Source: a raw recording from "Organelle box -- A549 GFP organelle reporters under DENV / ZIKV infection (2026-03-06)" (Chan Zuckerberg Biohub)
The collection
Live A549 human lung adenocarcinoma cells, each well carrying one GFP-tagged organelle marker, were imaged in 3D every 6 h on a spinning-disk confocal in two uninfected wells, a Dengue-infected well and a Zika-infected well. It allows organelle markers and label-free images to be compared across conditions.

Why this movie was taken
It is one uninfected control field (well A5) for the ATP1B3 marker; 18 uninfected fields and 9 per virus were filmed with it. Left: GFP-tagged ATP1B3, a plasma membrane marker, as a maximum projection that may not span the whole cell depth, shown with gamma 0.7; the brightest parts can saturate. Right: label-free phase of the same field, one plane, reconstructed from brightfield. No virus was added to this well. There are only 4 frames, at 0, 6, 12 and 18 h after the first, so cells can move, divide or detach unseen between frames. Scale 0.353 µm per pixel. Bleaching, drift and focus were not corrected. Fields of one well may overlap and are not independent replicates. The field was not chosen for any event and may be uneventful.

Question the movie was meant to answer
Without virus, do the distribution and brightness of ATP1B3-GFP, and the shape, number and arrangement of the cells, change or stay the same over 18 h?

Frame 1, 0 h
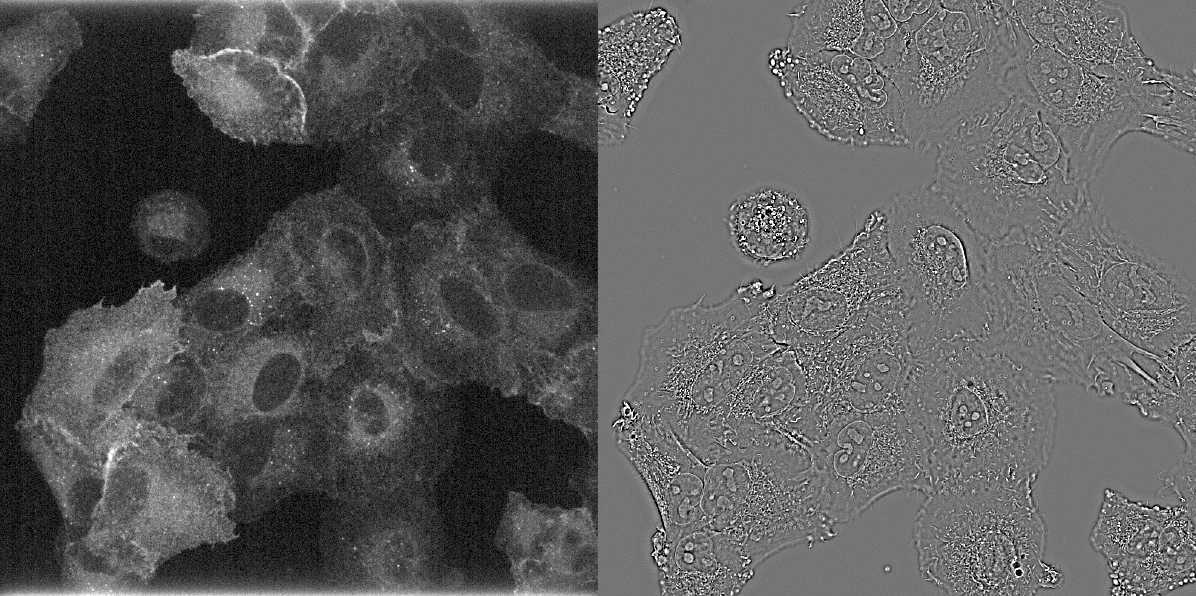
These A549 cells keep their sodium and potassium gradients with the Na,K-ATPase, a pump that exports three Na⁺ and imports two K⁺ per ATP. ATP1B3 is one of its β subunits. From other work, β subunits pair with the catalytic α subunit in the ER, help it fold and escort it through the Golgi to the plasma membrane; endocytosis later retrieves some pumps. ATP1B3-GFP therefore reports where the subunit is, not how fast the pump runs. With no virus, this field tests how much that distribution and the cell layer change on their own over 18 h.

The cells now form a spread, subconfluent epithelial sheet with open spaces, and their nuclei and nucleoli look intact. ATP1B3 covers the cell surfaces and is strongest along ruffled free margins and some contacts, where folded or overlapping membranes probably add signal. It is excluded from nuclei, while perinuclear haze and rims suggest a pool in the ER, and puncta are probably endosomes, lysosomes or Golgi-derived carriers. Neighbours differ clearly in brightness, so expression or surface delivery probably varies between cells. One isolated cell is round and granular; a dark, off-centre area resembling a nucleus argues against metaphase, leaving weak attachment, early division or stress possible.

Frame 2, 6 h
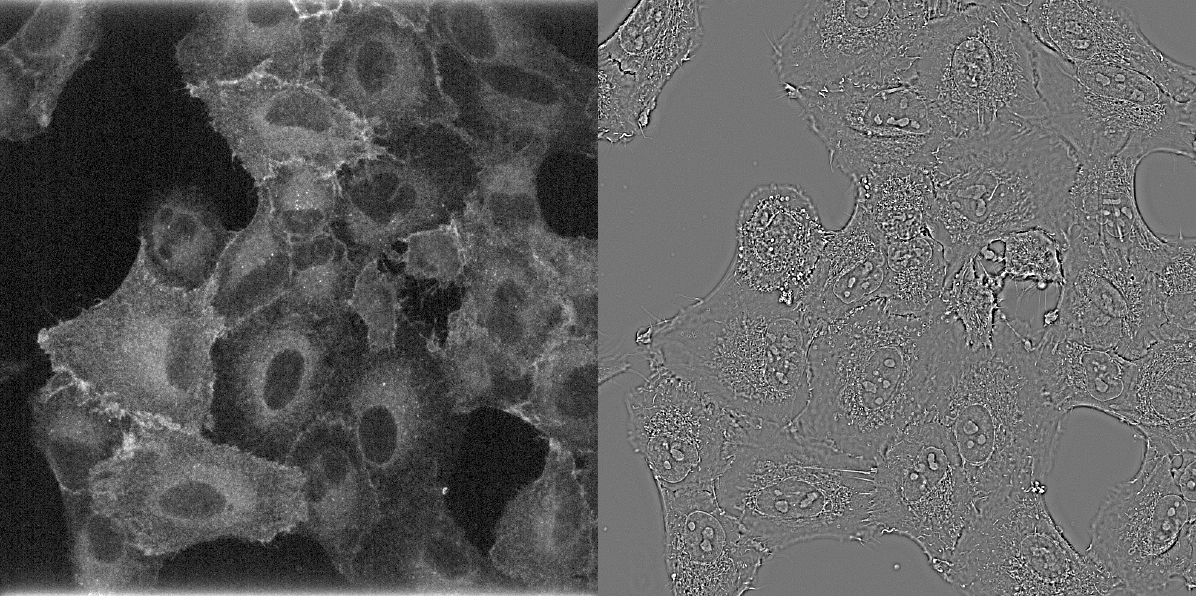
Over 6 h the cells rearrange and the sheet gains cell-cell contact, while ATP1B3 keeps its basic distribution. The cells have filled much of the gap between the upper and central groups, probably by crawling, spreading and perhaps dividing. The cell in the isolated cell's place is broader and now joins the sheet, with a lobed or folded nucleus. If it is the same cell, attachment and spreading fit better than lethal stress, but it remains granular.

In the centre, two small, angular cells or cell pieces border a new gap, with fine strands crossing it. They could be daughters respreading after division or cells retracting; no mitosis was caught, and their nuclei are unclear.

ATP1B3 still covers surfaces, stays out of nuclei and marks ruffled margins, and now outlines more contacts, probably where membranes overlap. Bright puncta away from the ruffles fall by about a quarter. Other uninfected fields lose them too, so exchange of cells in this field is not enough to explain it; altered trafficking, bleaching or focus could. This much remodelling needs no virus.

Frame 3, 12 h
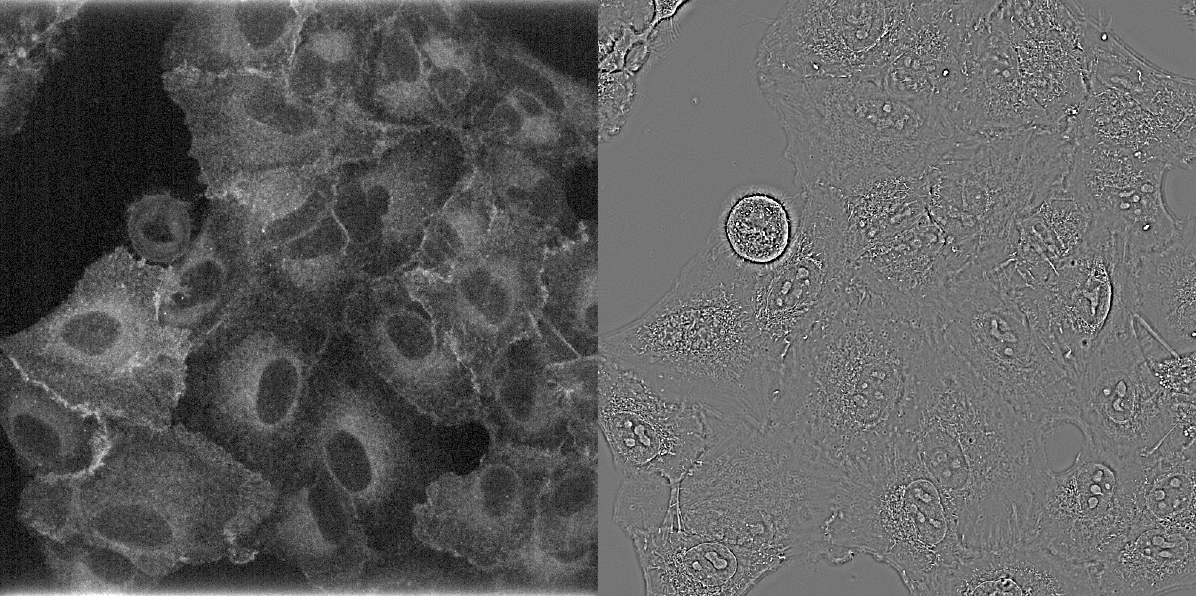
The sheet closes its central gap and extends into the open spaces at right, so contact between cells keeps increasing. The two small angular pieces can no longer be identified; flat cells with clear nuclei and nucleoli cover their site. Respreading or neighbours crawling in would both explain this, so lasting retraction of the whole area is unlikely.

At the left margin, where the granular cell had attached, a smooth sphere about 23 µm wide now sits. If it is the same cell, its spreading was reversed, probably by loss of adhesion and increased cortical tension. Fine radial threads at its edge look like retraction fibres; other cells leave these when rounding either for mitosis or on detachment (PMC10165398). Its ATP1B3 forms a rim and an inner ring around a dark, irregular centre about 10 µm long, with no clear nuclear outline in phase. This could be condensed chromosomes in mitosis or a shrunken nucleus. The smooth, unblebbed outline allows division, but its earlier granularity keeps stress possible.

Below it, the bright cell's nucleus sits about 34 µm farther toward the free edge, probably through migration. ATP1B3 persists at its contact with the lower neighbour, as a narrower, more continuous line (about 2 rather than 3.5 µm wide). Elsewhere the surface and perinuclear pattern is retained; a slight dimming comes with softer phase detail, so focus may explain it as well as bleaching.

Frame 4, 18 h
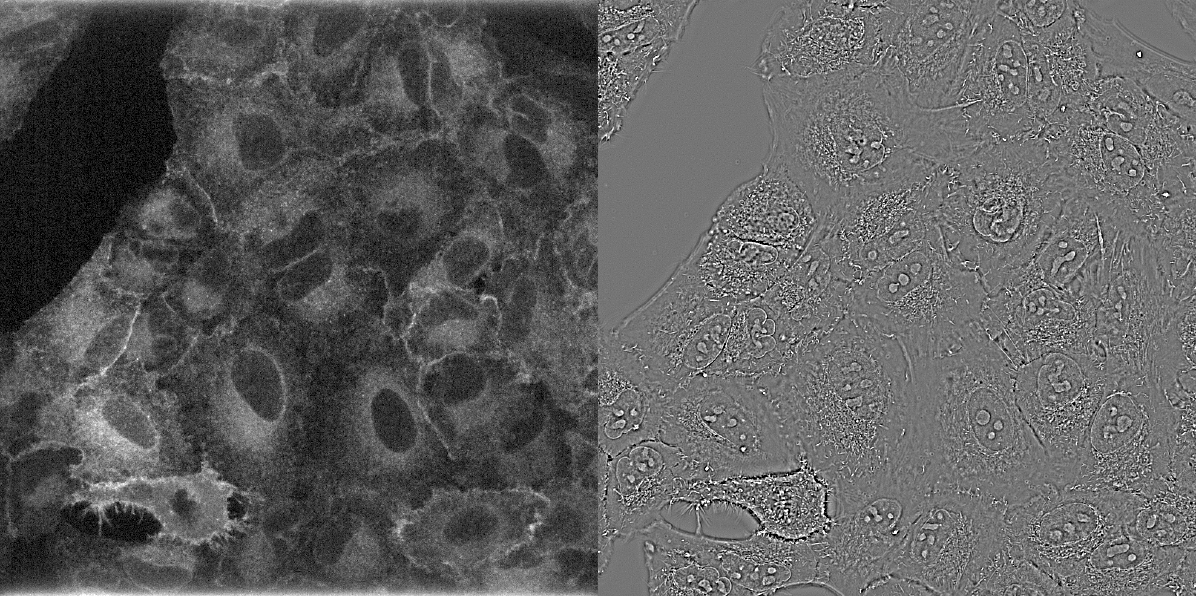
The sheet keeps closing over its gaps, including the one beside the lower-right cells, while a single lower-left cell contracts. Where the 12 h sphere sat, two compact, granular cells now lie side by side with a contact between them, each with a nucleus. They are probably its daughters respreading, which favours mitosis over the stress reading, although no division was caught and neighbours could have moved in.

Below, where a broad, flat cell had spread, a small granular cell is pulled into a tapered body covering about a third of that area. It is probably the same cell, with actomyosin pulling its edges in while adhesions still hold thin retraction fibres across a new gap. Its mean ATP1B3 signal is nearly twice the flat cell's, but the signal summed over its outline is no higher, so membrane crowded into a thicker, smaller body probably explains the brightness without new synthesis. The small, irregular dark centre, under 10 µm long and without a clear nuclear outline in phase, fits early mitosis or a shrunken nucleus; this frame cannot decide.

Elsewhere ATP1B3 keeps its surface, contact and perinuclear pattern, so over 18 h uninfected cells rearrange, and single cells round or retract, without a sheet-wide redistribution.

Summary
A549 cells use the Na,K-ATPase to hold their Na⁺ and K⁺ gradients. From other work, β subunits such as ATP1B3 help the pump fold and reach the plasma membrane (PMC8192048). At 0 h the cells form a subconfluent sheet, with ATP1B3 over their surfaces, strongest at ruffled margins and some contacts, and absent from nuclei. By 6 h the cells have filled much of the gap between the upper and central groups, while a new gap with angular cells or cell pieces opens centrally. By 12 h that gap has closed and a smooth sphere about 23 µm wide stands at the left margin, where a granular cell had attached. At 18 h two compact cells occupy its place, probably its daughters. The right-hand openings have largely filled, while one lower-left cell has contracted onto retraction fibres. Crawling, spreading and probably division drive this closure. Through it all, ATP1B3 keeps its surface, contact and perinuclear pattern, so delivery and retrieval probably stay near balance.

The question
Largely answered for this field. Without virus, ATP1B3's basic distribution stays the same in all four frames. Its mean brightness over the covered area varies by only about 12% between frames, and three other uninfected fields share no common trend, one falling and two rising. Bright puncta drop by about half between 0 and 18 h here, and by roughly 40–60% in those fields, so this is not peculiar to this field; trafficking, bleaching or focus could explain it. Line-like signal at contacts and ruffles rises from 0 to 6 h and then shows no steady trend. Brightness varies between cells, and the contracted cell at 18 h is locally bright. Focus and incomplete cell depth still limit small comparisons. Cell shape and arrangement clearly change: the sheet grows from about 72% to 80, 87 and 89% of the field, and single cells round or retract. More nuclei appear by 18 h, but division cannot be separated from cells entering. No infected field was compared.

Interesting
1. A granular cell, a smooth sphere and then two adjoining cells occupy one site at 6, 12 and 18 h. This could be mitosis in a cell that attached late. A second field of the same well shows paired cells joined by a narrow bridge at 12 h, as expected of recent division without virus. I am moderately confident, because identity was not tracked. Imaging every 5–10 min with a chromatin dye would test it.

2. One lower-left cell shrinks to about a third of its area at 18 h, with nearly doubled mean ATP1B3 and retraction fibres. Its summed projected signal does not rise, so crowded or folded membrane is more likely than new synthesis, although a maximum projection cannot prove it. Whether it is entering mitosis or stressed is unresolved. Full-depth stacks, a second membrane marker, and chromatin and caspase reporters would separate these.

3. One ruffled contact narrows from about 3.5 to 2 µm between 6 and 12 h. It may be maturing: in other epithelia, β1 subunits bridge neighbouring cells (PMC6539428), but that is not shown here for ATP1B3. Contact lines do not increase steadily across this field or consistently in other uninfected ones, and membrane overlap alone could explain this, so confidence is low. Imaging with E-cadherin and a lipid membrane marker would test enrichment, and ATP1B3 knockdown with an adhesion assay would test function.

